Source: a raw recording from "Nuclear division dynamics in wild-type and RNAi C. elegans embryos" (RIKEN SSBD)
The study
A collection of 3D time-lapse DIC recordings of early C. elegans embryos, either wild type (N2) or with one gene silenced by RNAi, made to measure nuclear division dynamics. No paper accompanies the record used here.

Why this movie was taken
It is one recording of many, of one embryo after RNAi of Y43F4B.6; the record does not describe the gene's function or how strongly it was silenced. Nobody chose it for what it shows, so it may be uneventful. Imaging is label-free DIC, so there is no fluorescent marker and grey levels reflect optical contrast. The six panels (three across, two down) are six focal planes of the same embryo, 3.5 µm apart, in reading order; a nucleus can pass from one panel to the next, and material between or beyond these planes may be missed. Scale 0.158 µm per pixel. There are 180 frames, 40 s apart, from 0 to 119.3 min of recording; time since fertilisation is not recorded. Anterior is not marked. Each frame was shrunk and divided by its median brightness, so overall brightness changes over time are not meaningful. In this copy 21 frames are missing and appear black.

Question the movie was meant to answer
When and where do nuclei divide in an early embryo after RNAi of Y43F4B.6, and how does this compare with wild type?

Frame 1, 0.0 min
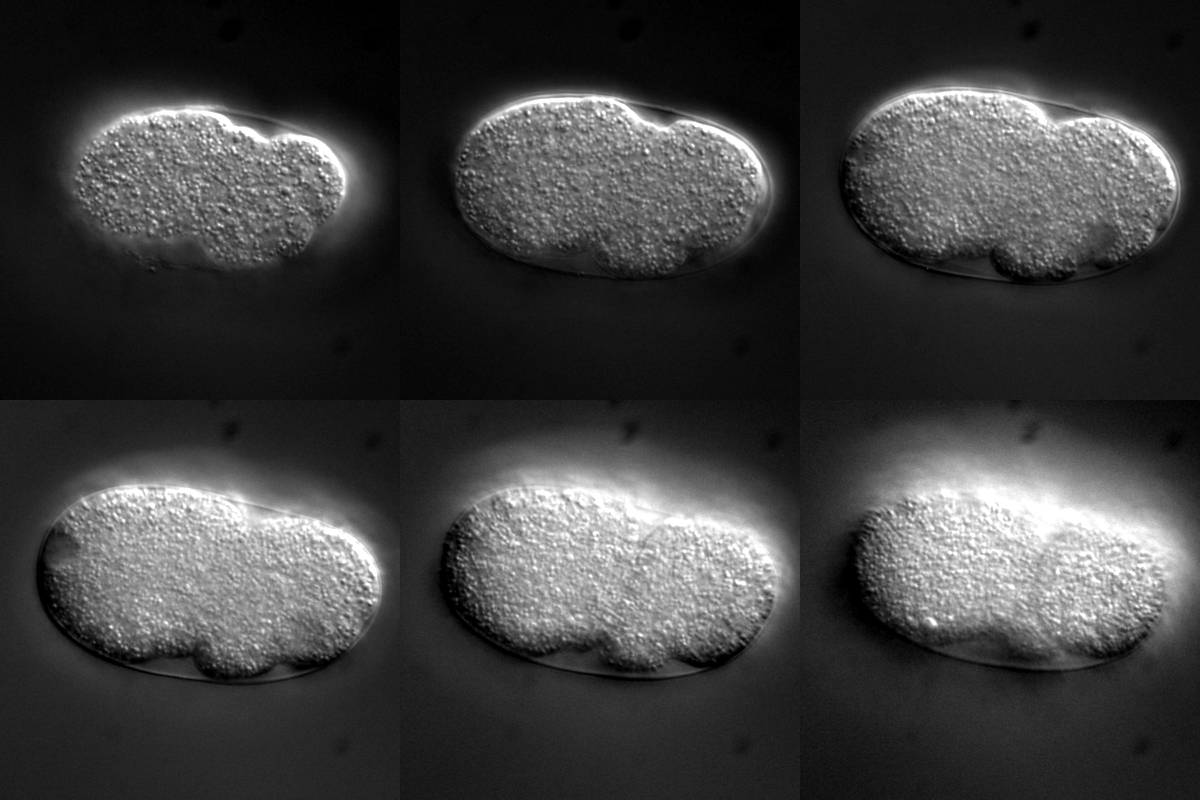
This is a one-cell *C. elegans* embryo inside its eggshell. Its cytoplasm is packed with yolk granules, which give the grainy DIC texture; nuclei exclude granules and appear as smooth patches. After fertilisation in wild type, the oocyte completes meiosis and maternal and paternal pronuclei form near opposite ends. Sperm-derived centrosomes mark the posterior, and actomyosin flows toward the anterior, carrying PAR polarity proteins with it. The pronuclei then meet, a spindle forms, and an unequal division yields a large AB and a smaller P1. The recording asks whether silencing Y43F4B.6 alters the timing or position of these and later nuclear divisions.

The zygote is now contracting its cortex, before first mitosis: deep indentations on both sides pull the surface away from the eggshell, yet no membrane separates two cells across the middle planes. This fits pseudocleavage, a transient furrowing driven by cortical myosin. A smooth patch near one end and a fainter one against the opposite pole are probably the two pronuclei, still apart. Because ruffling normally marks the anterior, the indented half is probably anterior and the smoother half posterior; pronuclear migration and the first spindle should test this. Nothing here yet distinguishes the embryo from wild type.

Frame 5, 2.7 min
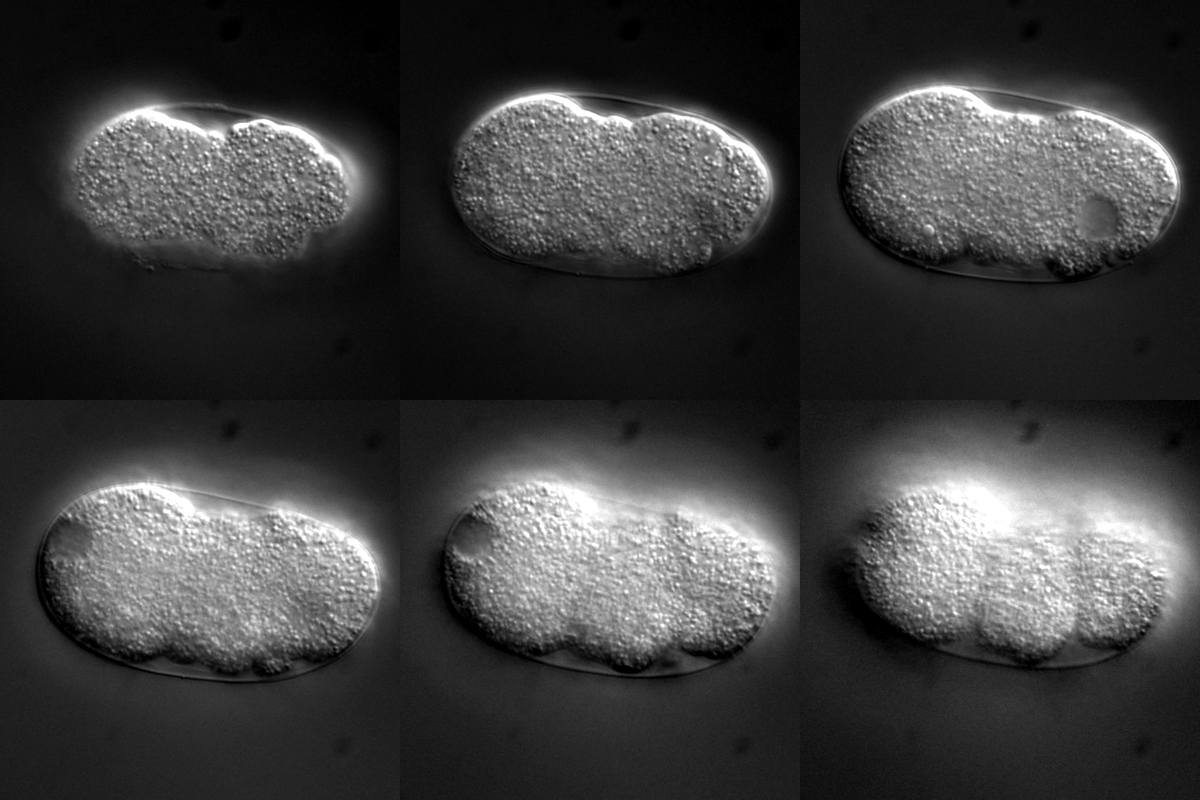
The zygote is remodelling its cortex while both pronuclei enlarge, so it is still before pronuclear migration. The furrows are not fixed: the deep cleft in the presumed anterior half relaxes after about 0.7 min, and new indentations open nearer mid-embryo, leaving a broad dip by 2.7 min. Near one surface two clefts now outline three lobes, but the cytoplasm stays continuous in the middle planes, so these are shallow constrictions, not cytokinesis. Such turnover fits patches of actomyosin contracting and relaxing in succession.

Both pronuclei are now clear, rounded, granule-free discs, consistent with chromatin decondensing and nuclear import swelling the envelope. One remains against the smooth pole's cortex, as expected of the paternal pronucleus beside its centrosomes; the other, probably maternal, lies deeper in the ruffled half. Neither has moved appreciably toward the other. The smooth end is still probably posterior, though the shifting furrows make ruffling alone a weak guide.

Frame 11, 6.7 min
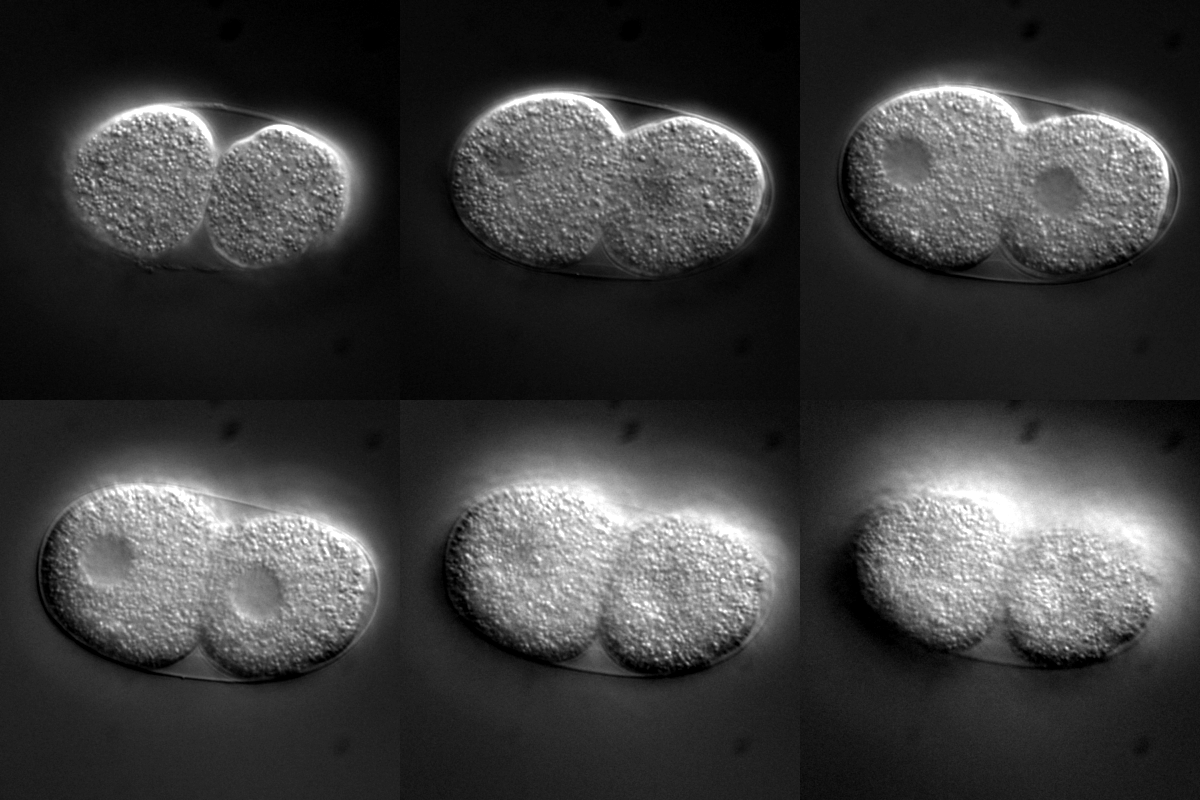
The zygote has gathered its scattered contractions into one deep pseudocleavage furrow, and its pronuclei have begun migrating. The three lobes resolve into two by 3.3 min, and the presumed anterior half then rounds up, so contractile cortex is probably now concentrated in a mid-embryo ring. The furrow cuts right through near the upper surface, but the middle planes still show a broad neck. With no spindle seen and one pronucleus in each lobe, this is not a two-cell embryo.

The paternal pronucleus leaves the smooth pole by 5.3 min. The maternal one barely moves until then, but shifts quickly toward mid-embryo by 6.7 min, and the gap between them falls from about two-thirds of the embryo's length to under half. In wild type, dynein draws the maternal pronucleus along microtubules from the sperm centrosomes, and it speeds up as it approaches. The late acceleration fits this and strengthens the case that the smooth pole is posterior.

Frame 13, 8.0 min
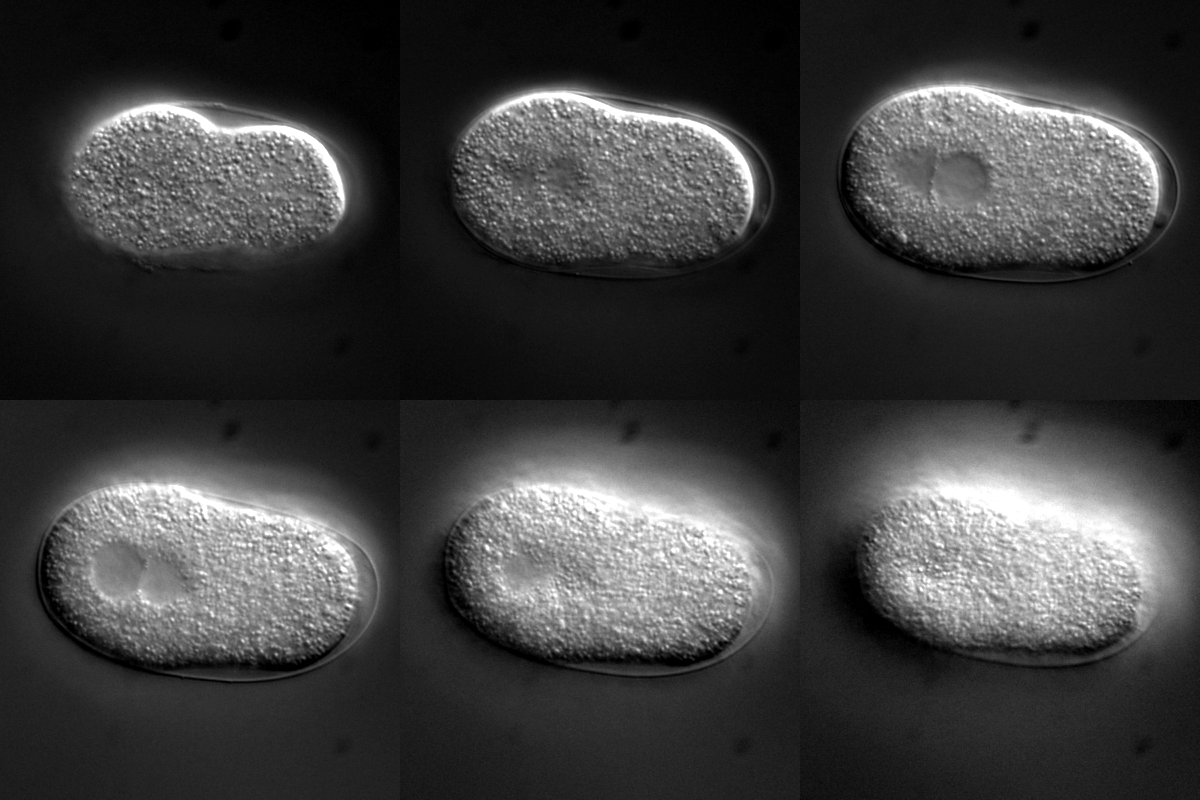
The maternal pronucleus has completed its migration and met the paternal one, while the pseudocleavage furrow has collapsed. By 7.3 min the maternal pronucleus is passing through the furrow's neck, directly confirming that the two lobes share one cytoplasm. By 8.0 min it has travelled about 15 µm since 6.7 min, roughly 11 µm/min, whereas the paternal pronucleus shifts only about 2 µm. This asymmetry fits dynein on the maternal envelope hauling it along the sperm aster toward the centrosomes. They abut about 70% of the way toward the presumed posterior pole, as in wild type, with a boundary still visible between the two envelopes.

The furrow stays deep until 7.3 min, then relaxes within 40 s to a shallow dip on one side, probably because actomyosin tension drops as the polarising cortical flow ends. The anterior cortex has drawn back from the eggshell. The pronuclei have not yet centred, and no spindle is visible.

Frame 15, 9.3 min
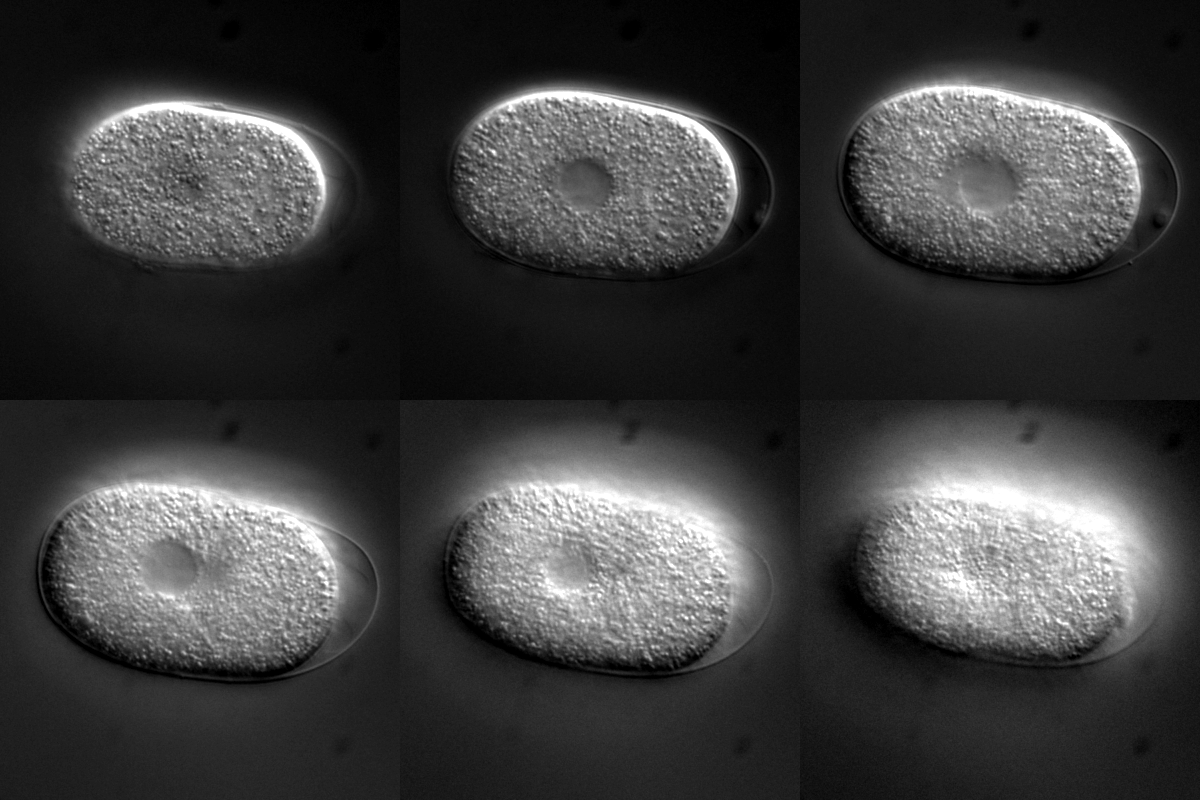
The joined pronuclei are centring and rotating, which prepares the first spindle to form along the long axis. The pair moves about 6 µm anteriorly and now lies close to mid-cell. The paternal pronucleus travels farther (about 8 µm, against 4 µm), so the two stop lying end to end along the embryo. By 9.3 min they are stacked in depth, one in the upper-middle planes and the other just beneath. In wild type, dynein pulling on astral microtubules moves and turns this complex, bringing the centrosomes at its junction onto the anterior-posterior axis. The turn seen here fits, though the centrosomes are not clearly resolved. Both pronuclei keep crisp outlines, so the envelopes are probably intact.

The pseudocleavage furrow has vanished, leaving a smooth ellipse. The anterior cortex draws back another 2 µm or so, and this shortening contributes to the central position. A small dark body in the widened anterior gap is probably a polar body, supporting the assigned polarity.

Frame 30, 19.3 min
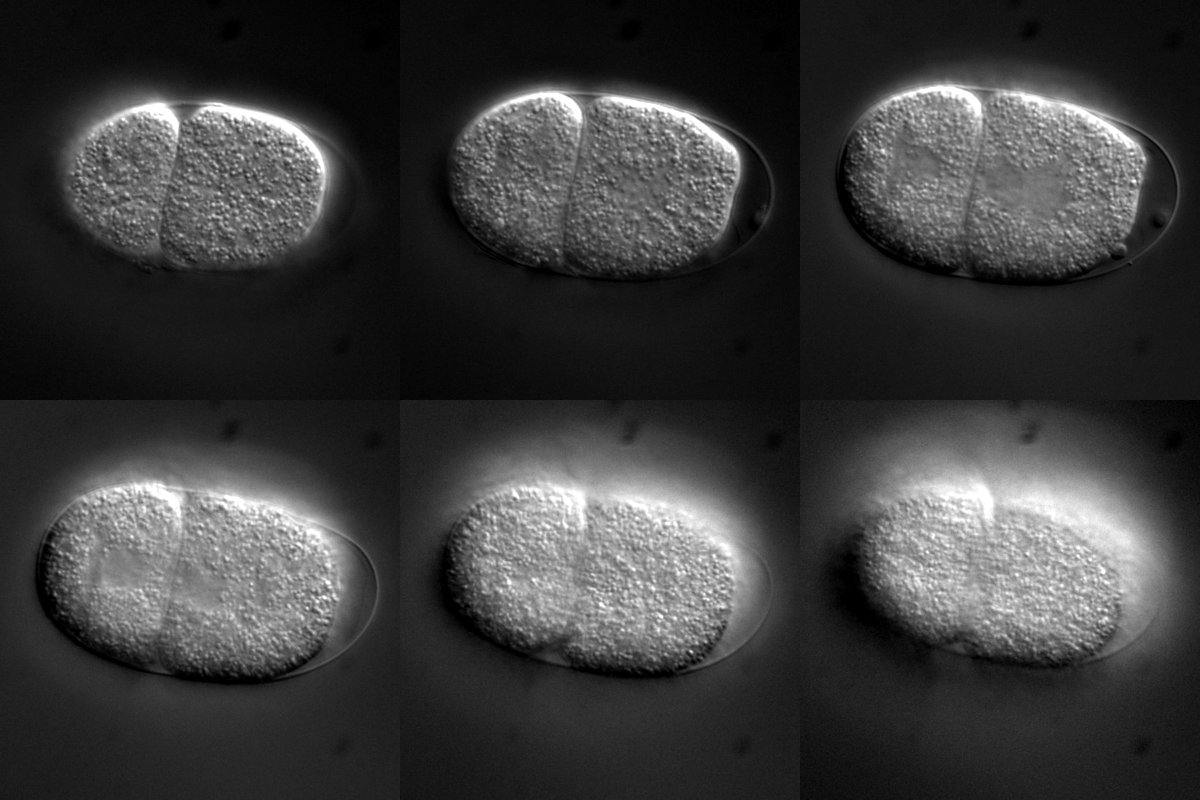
The zygote has completed its first mitosis and cleaved unequally. By 12.7 min the crisp pronuclear outlines have shrunk and blurred, fitting nuclear envelope breakdown. By 14.7 min an elongated granule-poor zone lies roughly along the long axis, probably the spindle, so the preceding rotation succeeded. By 16.0 min clear areas occupy both ends, consistent with anaphase separation and growing asters, and the cortex indents between them. Unlike pseudocleavage, this furrow ingresses from both sides by 17.3 min, and by 19.3 min a continuous boundary crosses the middle planes.

The cut lies about 40% of the way from the smooth pole, making that smaller cell P1 and the larger one AB. This strongly supports the assigned polarity. In wild type, PAR-dependent cortical dynein pulls harder on the posterior aster, displacing the spindle. P1's clear zone has a straight, plate-like edge, perhaps its flattened aster; AB's is more diffuse. Neither daughter nucleus has a crisp outline yet, which suggests telophase. AB's anterior cortex has become angular. Nothing here clearly departs from wild type.

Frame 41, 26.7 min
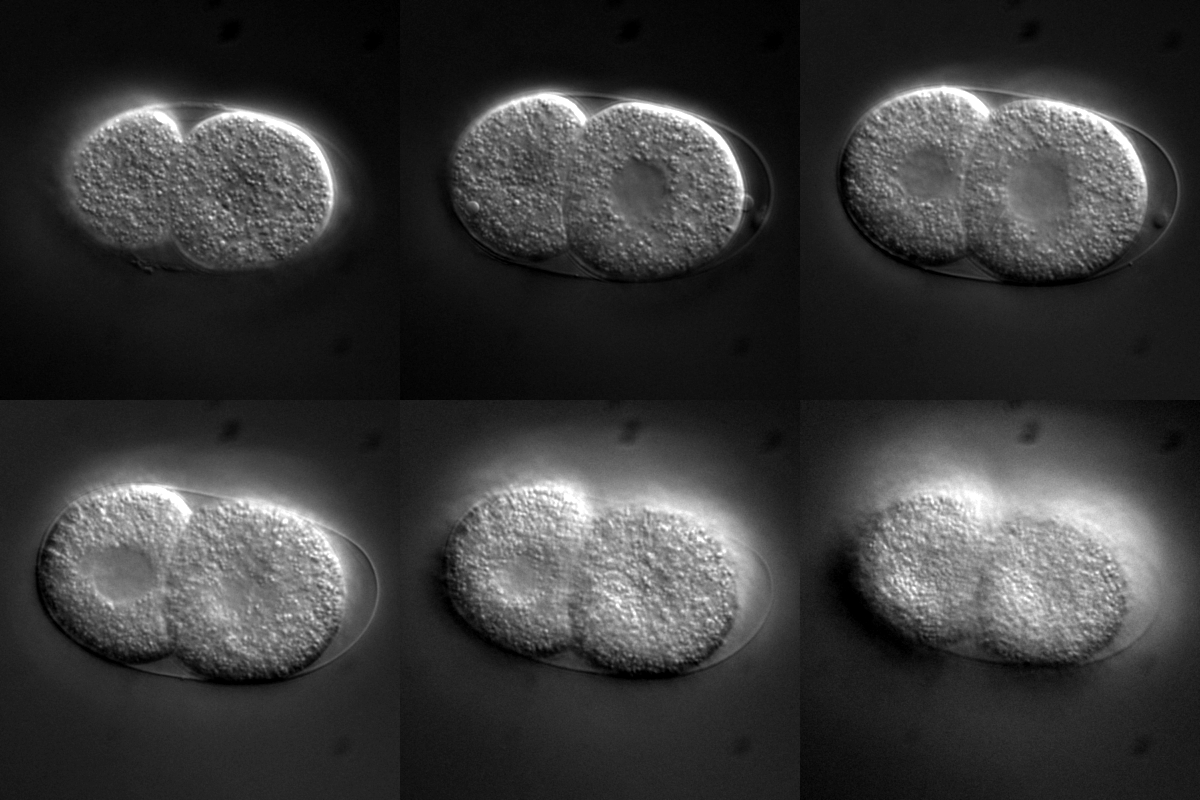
The two daughters have completed most of a short interphase, and AB's nucleus has swollen ahead of P1's, ready for mitosis. By 20.7 min granule-free nuclei are re-forming in the lower-middle planes, AB's close to the new boundary; they then enlarge, consistent with nuclear import after envelope reassembly. AB's nucleus moves away from the boundary to near mid-cell and up about one focal plane, probably centred by its centrosomes' microtubules. P1's stays deeper, slightly toward AB.

At 26.7 min AB's nucleus is at its largest, still round and sharply bounded, so its envelope is probably intact and breakdown has not begun. P1's nucleus is also clearly outlined, but smaller. In wild type AB divides about two minutes before P1 (PMC7859328), because PAR polarity gives AB more of the mitotic activators PLK-1 and cyclin B3 and because replication is delayed in P1. The nuclei here do not yet show that order.

Both cells round up, AB's angular anterior smoothing and the clefts between them widening, as expected when cortical tension rises before mitosis.

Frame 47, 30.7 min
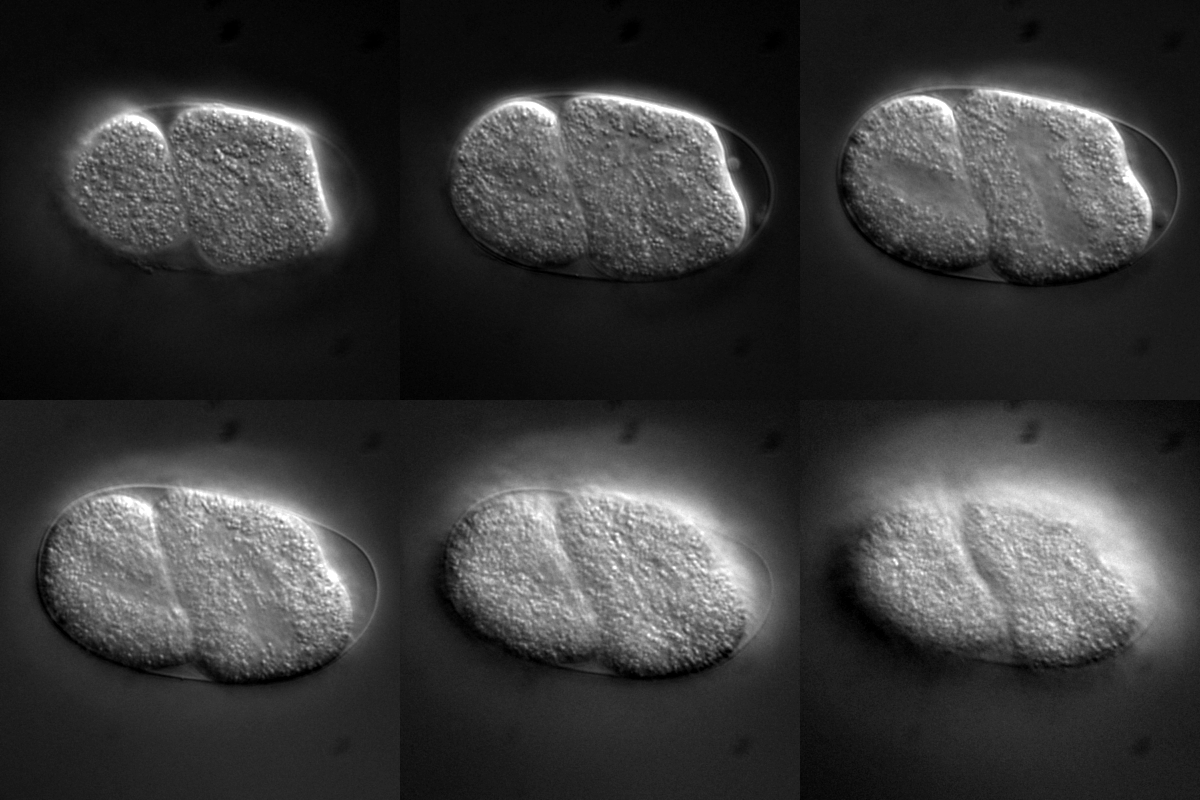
AB has broken down its nuclear envelope, entered anaphase and begun to cleave, and P1 has followed it into mitosis with a spindle at right angles. AB's nucleus is still distinct at 27.3 min; its edge roughens at 28.0, and by 28.7 yolk granules have moved into the rim of the clear zone. P1's nucleus stays well outlined at 28.7 min but has become a clear band along the long axis by 30.7 min. P1 therefore lags by roughly 1 to 3 min, which spans the wild-type value. In wild type, P1's centrosomes rotate onto this axis; the band fits that, though the rotation itself was not seen.

By 30.7 min AB has widened across the eggshell, with a transverse clear band tilted deeper toward one end and an indentation in its free anterior cortex, fitting an early furrow. The anterior cortex and the AB-P1 boundary now slant, probably because the elongating spindle is skewing within the shell, which would place one daughter anteriorly (ABa) and the other posteriorly (ABp).

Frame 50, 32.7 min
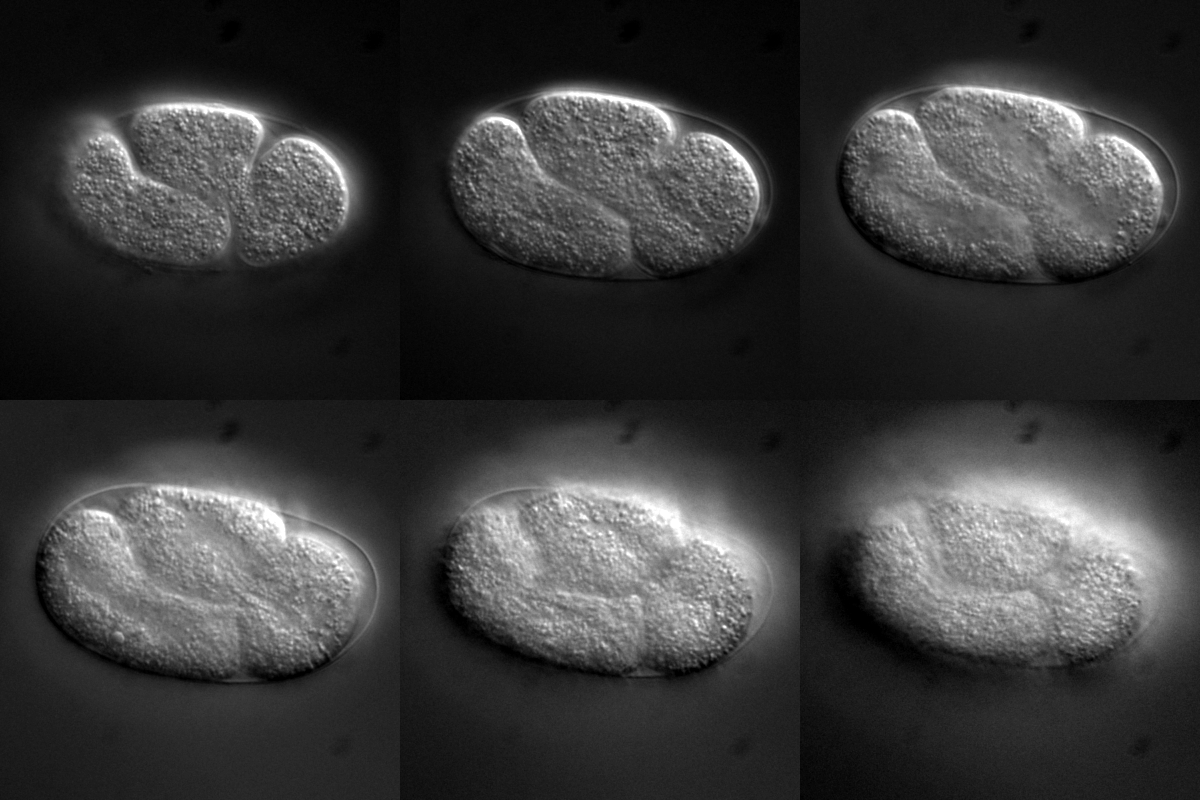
AB is cleaving into an anterior daughter, ABa, and a posterior one, ABp, and its skewing division is laying out the dorsal-ventral axis. The indentation in AB's free cortex has become a deep cleft, and a second notch opposes it where AB meets P1. Near the upper surface the two furrows nearly meet, but granular cytoplasm still seems continuous between the daughters in the middle planes, so cytokinesis is probably not finished.

ABa rounds into the formerly empty anterior gap, while ABp slides back over P1. This bears out the skew suggested at 30.7 min: the shell probably forces the transverse spindle to tilt as it lengthens. ABp's side should become dorsal.

P1 stretches and bends beneath ABp, its tip advancing about 6 µm to reach ABa. Its clear zone lies along this elongated body, fitting a lengthening spindle, probably in anaphase. P1 shows no clear furrow of its own, so it still lags AB. This arrangement matches wild type.

